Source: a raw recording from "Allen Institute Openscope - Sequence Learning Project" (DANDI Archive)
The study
Head-fixed mice on a running wheel passively watch three 2 s greyscale natural movie clips (A, B, C) while a multi-plane two-photon microscope images four visual cortical areas at two depths each. Random-order sessions come before and after training with the fixed order A-B-C. The project asks whether cortical neurons come to predict a learned sequence, and whether any such prediction is common to several areas.

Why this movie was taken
It is one excerpt of many, not chosen for its content, and may be uneventful. It covers A-B-C repeats 101-111 of 500, 10 min into a training session, with two earlier training sessions on record. Awake female mouse 677038 (Cux2-CreERT2;Camk2a-tTA;Ai93), primary visual cortex, 166 µm deep. GCaMP6f in upper-layer excitatory neurons brightens when a cell fires. Left: fluorescence. Right: the same field as dF/F against each pixel's median in this clip, 0 to +32%. Clips run back to back: C at 0.8 s, A at 2.8 s, B at 4.8 s, and so on. Running speed is 0-1 cm/s. 142 frames over 59.26 s (about 0.42 s each, four raw frames averaged); 1.16 µm per pixel. Motion-corrected, cropped, shrunk and smoothed; flickering speckle is noise, and brief or weak signals may be lost.

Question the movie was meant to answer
Which cells, if any, change brightness during the repeated sequence, when, and is there any consistent relation to the clips?

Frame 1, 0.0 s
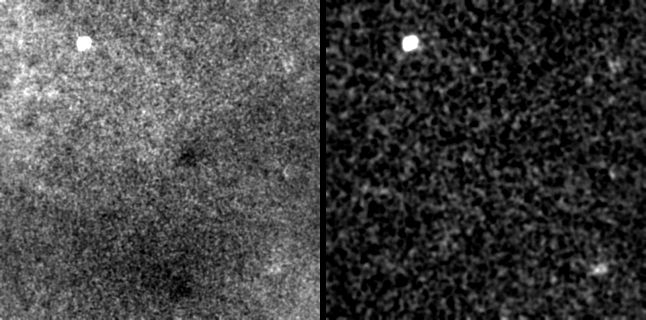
The upper-layer excitatory neurons of mouse primary visual cortex are mostly quiet here, with one cell strongly active. These Cux2-lineage pyramidal cells combine thalamic and layer 4 visual drive with local recurrent input, inhibition and feedback from higher areas. Spikes open voltage-gated calcium channels, and the calcium binds GCaMP6f, which brightens quickly and fades over several hundred milliseconds, so each frame reports recent firing rather than single spikes. In other work, layer 2/3 responses to natural movies are sparse, with each cell preferring a few moments.

The mouse has already met the A-B-C order in two training sessions, so a cell could follow the features of one clip, anticipate the next, or fire with internal state. Because she is almost stationary, locomotion should add little drive.

Clip B is about 1.2 s old. One compact, soma-like source is bright in raw fluorescence and exceeds +32% over its own median, so it has probably just fired a burst; its apparent width is exaggerated by saturation and smoothing. A second, weaker source in the opposite corner is modestly raised and may be another active cell. Elsewhere, the diffuse glow is probably neuropil and out-of-focus indicator, and the dark patches may be vessels. Only recurrence at the same point in later B clips could link the bright cell to the stimulus.

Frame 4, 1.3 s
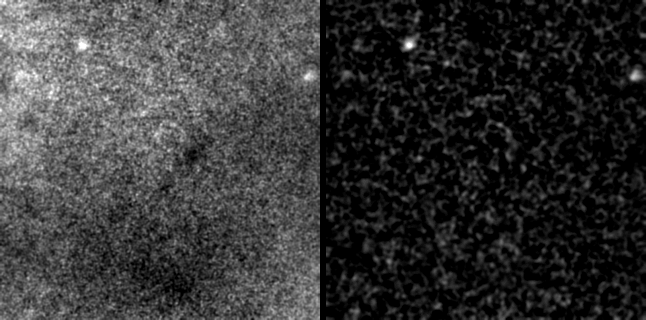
The strongly active neuron has probably stopped or sharply slowed its firing as clip B gives way to C. Its GCaMP6f signal stays saturated to 0.4 s, contracts by 0.8 s and is only a small, weaker spot by 1.3 s, as expected while calcium is pumped out and unbinds from the indicator. The spot shrinks because less of it is clipped, which supports a compact soma. Saturation hides when the firing ended.

A second neuron, at the lateral edge of the field, brightens by 0.8 s and remains raised at 1.3 s, so it probably fired around the B-C switch. Averaging cannot separate late-B drive, a response to C's onset, anticipation of C or spontaneous firing, and one trial shows no stimulus lock. The weaker source noted at 0.0 s was gone one frame later, so it may have been a brief transient or noise. Most of the population remains without detectable activity.

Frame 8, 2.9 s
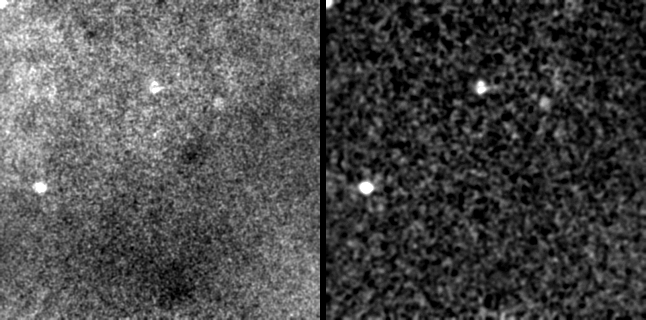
A new, small group of neurons fires around the change from clip C to A, after the earlier activity has died away. The first cell and the edge cell are almost back to baseline by 1.7 s, as expected when firing stops and calcium is cleared, and the sampled population shows no clear activity through most of C. By 2.9 s, about 0.1 s after A began, one compact soma is strongly bright, a two-lobed source that may be a soma or adjoining processes is nearly as bright, a third source is weaker, and one cut off by the field corner has brightened after at most a faint rise at 2.5 s.

Diffuse dF/F also rises across the field, but dim and bright tissue gain nearly the same absolute signal. Neuropil activity should add more where there is more indicator, so most of this rise is probably screen light reaching the detector, with at most a small neuropil share; it cannot explain the isolated bright cells. Visual drive from A's opening is the simplest guess for those; each averaged frame is too coarse to exclude late-C responses or anticipation, and only later C-A changes can test repeatability.

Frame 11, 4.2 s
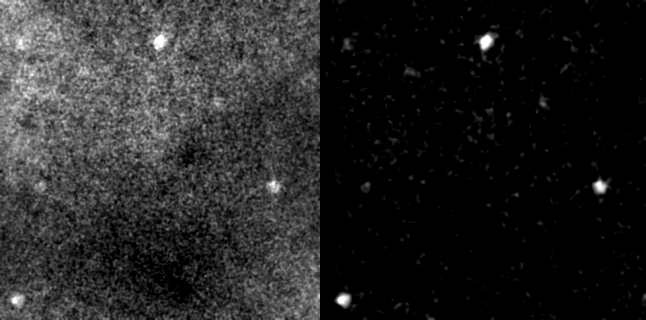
As clip A plays, activity passes from one small set of neurons to another, which fits the sparse, staggered responses expected if each cell prefers different moments. The strong cell from A's onset stays saturated to 3.4 s, then dims and is nearly back to baseline by 4.2 s, so its firing has probably stopped and calcium is being cleared. Its weaker companion peaks at 3.4 s and falls sharply. A cell on the far side rises at 3.8 s and strengthens, and two more become bright by 4.2 s, about 1.4 s into A, one after a faint rise and the other abruptly. Another soma, about 35 µm from the cell that was active at 0.0 s, brightens only weakly and briefly at 3.8 s. Only later A clips can show whether this order repeats.

Diffuse dF/F falls stepwise to below its median, and dim and bright tissue lose the same absolute signal. That uniform fall fits screen light following the movie better than neuropil activity subsiding.

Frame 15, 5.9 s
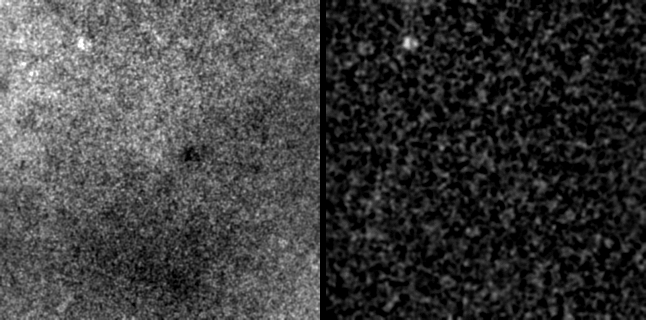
The neuron that was bursting when the movie began fires again at the same part of clip B, the first recurrence of any cell here. Its soma is moderately bright at 5.9 s, 1.1 s into B, against 1.2 s into the previous B, and it was dark through clip A. It is weaker than before and unsaturated so far, which could reflect fewer spikes or a frame taken before the peak. One repeat suggests drive from that moment of B but does not establish it.

Activity had meanwhile moved on from clip A. Two of the three late-A cells keep only a faint signal at 4.6 s and the third is near baseline, so firing has probably stopped and calcium is being cleared. An elongated, beaded source appears at 4.6 s, before B began, strengthens by 5.0 s and is gone by 5.5 s. Its shape suggests an active dendrite stretch or adjoining small processes, and its early start argues against B's onset as the initial trigger. A source cut off by the field edge is bright at 5.5 s only.

Diffuse dF/F climbs from 5.0 s and stays raised through 5.9 s. Dim and bright tissue rise almost equally, so screen-light leakage is the likelier main source.

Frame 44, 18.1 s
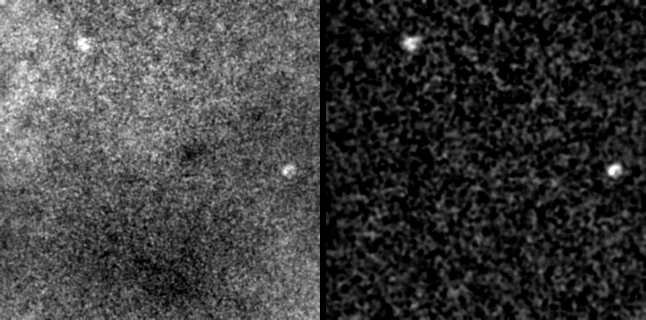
Two upper-layer neurons now fire repeatedly deep in clip B, so stimulus-locked responses are becoming likely. The cell that was active at 0.0 s has responded in four consecutive B clips, 1.1–1.6 s in, and falls dark between them as calcium clears: it is moderate near 6 s, saturated at 12.2 s and bright again now. A cell near the lateral edge has joined it in the last three, strongly at 6.3 s, but it also fired 0.8 s into C at 7.6 s, so it is less selective. Their varying strength could reflect trial-to-trial gain or coarse sampling.

Clip A engages other cells. Three fire together late in A at 10.1 s and again at 16.0 s, all of them active at 3.8–4.2 s too; two lie only about 25 and 35 µm from the B cells, and all are quiet when B begins. The cell that fired at A's onset returns more weakly 0.3–0.4 s into both later A clips. Firing deep within B suggests tuning to its features more than to its onset, but repeats in fixed order cannot exclude learned sequence effects.

Diffuse dF/F is again raised in B, in dim tissue as much as in bright, which points mainly to screen light.

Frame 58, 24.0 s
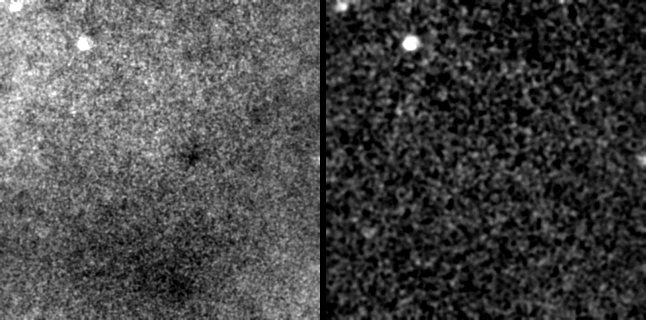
The same upper-layer neuron fires deep in clip B again, the fifth B clip in a row since the movie began, so a stimulus-locked response is now more convincing. Its GCaMP6f signal is dark 0.3 s into B and strong by 1.2 s, which argues against firing sustained from late A and points to drive within B. Learned timing remains possible because the order never changes.

Its partner near the lateral edge has not yet brightened, but it has usually peaked 1.4–1.7 s into B, so this is no proof of a miss. It was also weakly active 0.9–1.3 s into C, so it is less selective for B. Sources cut off by a corner and by the lateral edge brighten as well, suggesting a partly changing ensemble around one reliable cell.

The A-onset cell fires strongly again, saturated 0.6 s into A, its fourth A clip in a row; a cell that had fired late in A was bright at this onset instead, and both fade before B. The reliable cell's close neighbour responds only faintly late in this A, so its gain also varies between trials. Diffuse dF/F rises again in B, here somewhat more in bright tissue than in dim, so some neuropil activity may add to screen light.

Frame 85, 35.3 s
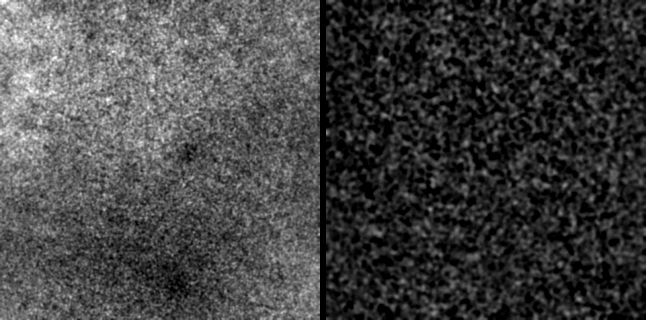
The same upper-layer neuron fires deep in clip B for the sixth B clip in a row. Its GCaMP6f signal is undetectable 0.6 s into B and saturated 1.5 s in, then gone 0.3 s into C, consistent with drive from a moment within the clip. The lateral-edge partner accompanies it, strongly at 24.4 s and weakly at 30.3 s, making five B clips in a row for that cell.

The first cell's close neighbour prefers clip A instead. It saturates 1.3 s into A at 28.2 s and again 1.2–1.7 s into the next A, and is near baseline now, 0.5 s into B; it has responded in all six A clips so far, sometimes faintly. Adjacent cells therefore prefer different clips. The A-onset cell also keeps its early phase, saturated 0.5 s into A at 27.3 s and weaker 0.4 s into the next A. Firing within A favours drive from the clip, though anticipation is not excluded.

Late in the C clip at 26 s several other cells fire together, then not in the following C, so not every burst is tied to the clips. The reliable cell's present silence is expected, because its window has not come. Diffuse dF/F again falls during A and rises with B, almost equally in dim and bright tissue.

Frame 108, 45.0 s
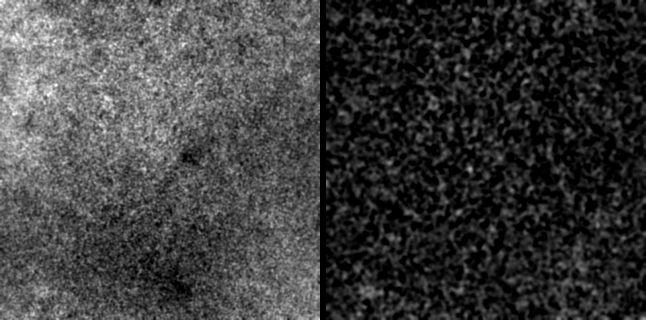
The set of responding neurons changes: the first B cell drops out while its lateral-edge partner keeps firing. In the two B clips of this interval the first cell stays at baseline, after six responses in a row. The partner is strong 0.9–1.3 s into the first and moderate 1.2–1.6 s into the second, so the stimulus still drives the local network and the loss is not shared by every cell.

Late clip A engages two widely separated sources, one by the field corner, which rise 1.1 s into A and become clearly bright 1.5 s in, while diffuse dF/F sinks, so screen light cannot explain them. Both fired at that phase at 4.2 s; the corner cell had skipped the five A clips between. Both are dark 0.4 s into B, as expected once firing stops and calcium is cleared. The A-onset cell and the first cell's close neighbour, each active in six consecutive A clips, are silent in this full A clip. The A clip that has just begun is too young to judge.

A lowered response gain, inhibition or a change of internal state could produce this exchange; none is measured here. A central source is active only briefly, 0.9 s into C.

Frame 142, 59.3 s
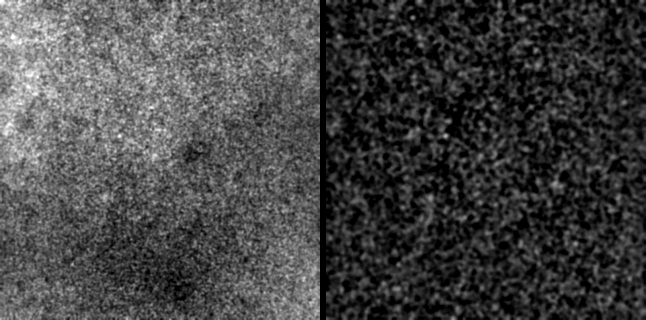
The upper-layer neurons end the movie with another late-A response, while neither B cell responds. The first B cell stays at baseline in the B clips that began at 46.8 and 52.8 s, and its lateral-edge partner, still active near 42 s, is now lost in noise too. Locking to B therefore survives only as a frequent response in this clip, not an obligatory one; variable gain, adaptation or altered internal state could silence it.

The neuron by the field corner instead becomes dependable. It fires 1.1–1.4 s into A at 46.2, 52.1 and 58.0 s, as it did at 40.3 s, making four A clips in a row. In the last it is strongest 1.2 s into A, shrinks by 1.6 s and is undetectable 0.5 s into B, consistent with a burst ending and calcium clearing. The other late-A cell fires weakly in some of the same clips, whereas the A-onset cell stays silent throughout. A different source brightens around the A-B change at 52.5–53.0 s. Firing within A favours visual drive over anticipation of B, but the fixed order cannot separate them.

Diffuse dF/F collapses late in B and in A, then rebounds early in C and B, as a uniform addition across dim and bright tissue that fits screen light better than neuropil.

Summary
Upper-layer pyramidal neurons combine visual, recurrent and feedback input. Their spikes admit calcium, which brightens GCaMP6f until it is cleared. Activity here is sparse and staggered: different small groups fire at different clip phases while most of the sampled population stays dark. The cell bright at 0.0 s fires 1.1–1.6 s into six consecutive B clips, to 30 s. A lateral-edge cell fires deep in seven consecutive B clips, from 6 to 42 s, and sometimes in C. A third cell fires about 0.3–0.6 s into six consecutive A clips, to 33 s. Late in A, a neighbour 35 µm from the first cell responds in six clips, to 34 s, and another cell in most clips throughout. After about 35 s the first B cell, the A-onset cell and the late-A neighbour fall silent; a corner cell seen late in A at 4.2 s returns in the last four A clips. Diffuse dF/F follows the clips, but dim and bright tissue change by nearly the same absolute amount, so it is probably mostly screen light.

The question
Largely answered for a handful of cells. At least six neurons have a consistent relation to the clips for part or all of the minute: two deep in B, one early in A and three late in A. Each beats a shuffle of the cycle timing. Another cell fires late in A or near the C-A change, less regularly. Fixed order alone cannot separate clip content from learned prediction. A random-order session of the same mouse three days later helps: at the matching position, probably the same cell, the first B cell fires 1.1–1.8 s into all six complete B clips, whether C, B or grey came before. The A-onset cell fires in five of six A clips, three of them after grey; its one miss is the A that directly follows another A. The late-A cells also reappear mainly in A. For these cells, drive by clip content is therefore much likelier than prediction of the sequence. The edge B cell lies outside that field, so it remains untested.

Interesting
1. Three reliable cells fall silent between about 33 and 35 s while the edge B cell continues to 42 s and the corner cell returns. The resting image is as similar before and after as within either part, so a focus shift is not evident, though a very small one cannot be excluded. Altered internal state, inhibition or fluctuating gain could explain the exchange. I am confident of the exchange, not of its cause. Pupil traces, a z-stack and later repeats would test it.

2. Close neighbours prefer different clips: pairs 25 and 35 µm apart divide between B and A. This fits local diversity of receptive fields in mouse visual cortex (PMC9072422) and the small overlap of cells responding to different natural images (PMC7018721). I am fairly confident for these pairs. Receptive-field mapping and many pairs would test whether distance matters.

3. The first B cell keeps its phase while its response varies from moderate (6.2 s) to saturated and prolonged (0.0 and 24 s), then vanishes, yet it answers B strongly in the random-order session three days later. In other V1 recordings, responses to repeated natural movies come in episodes with stable timing but unstable gain across weeks (PMC8397750). Similar gain changes may act here within a minute. I am moderately sure, since averaging and saturation distort amplitude. Unclipped, full-rate traces across all 500 repeats, compared with pupil size, would test it.

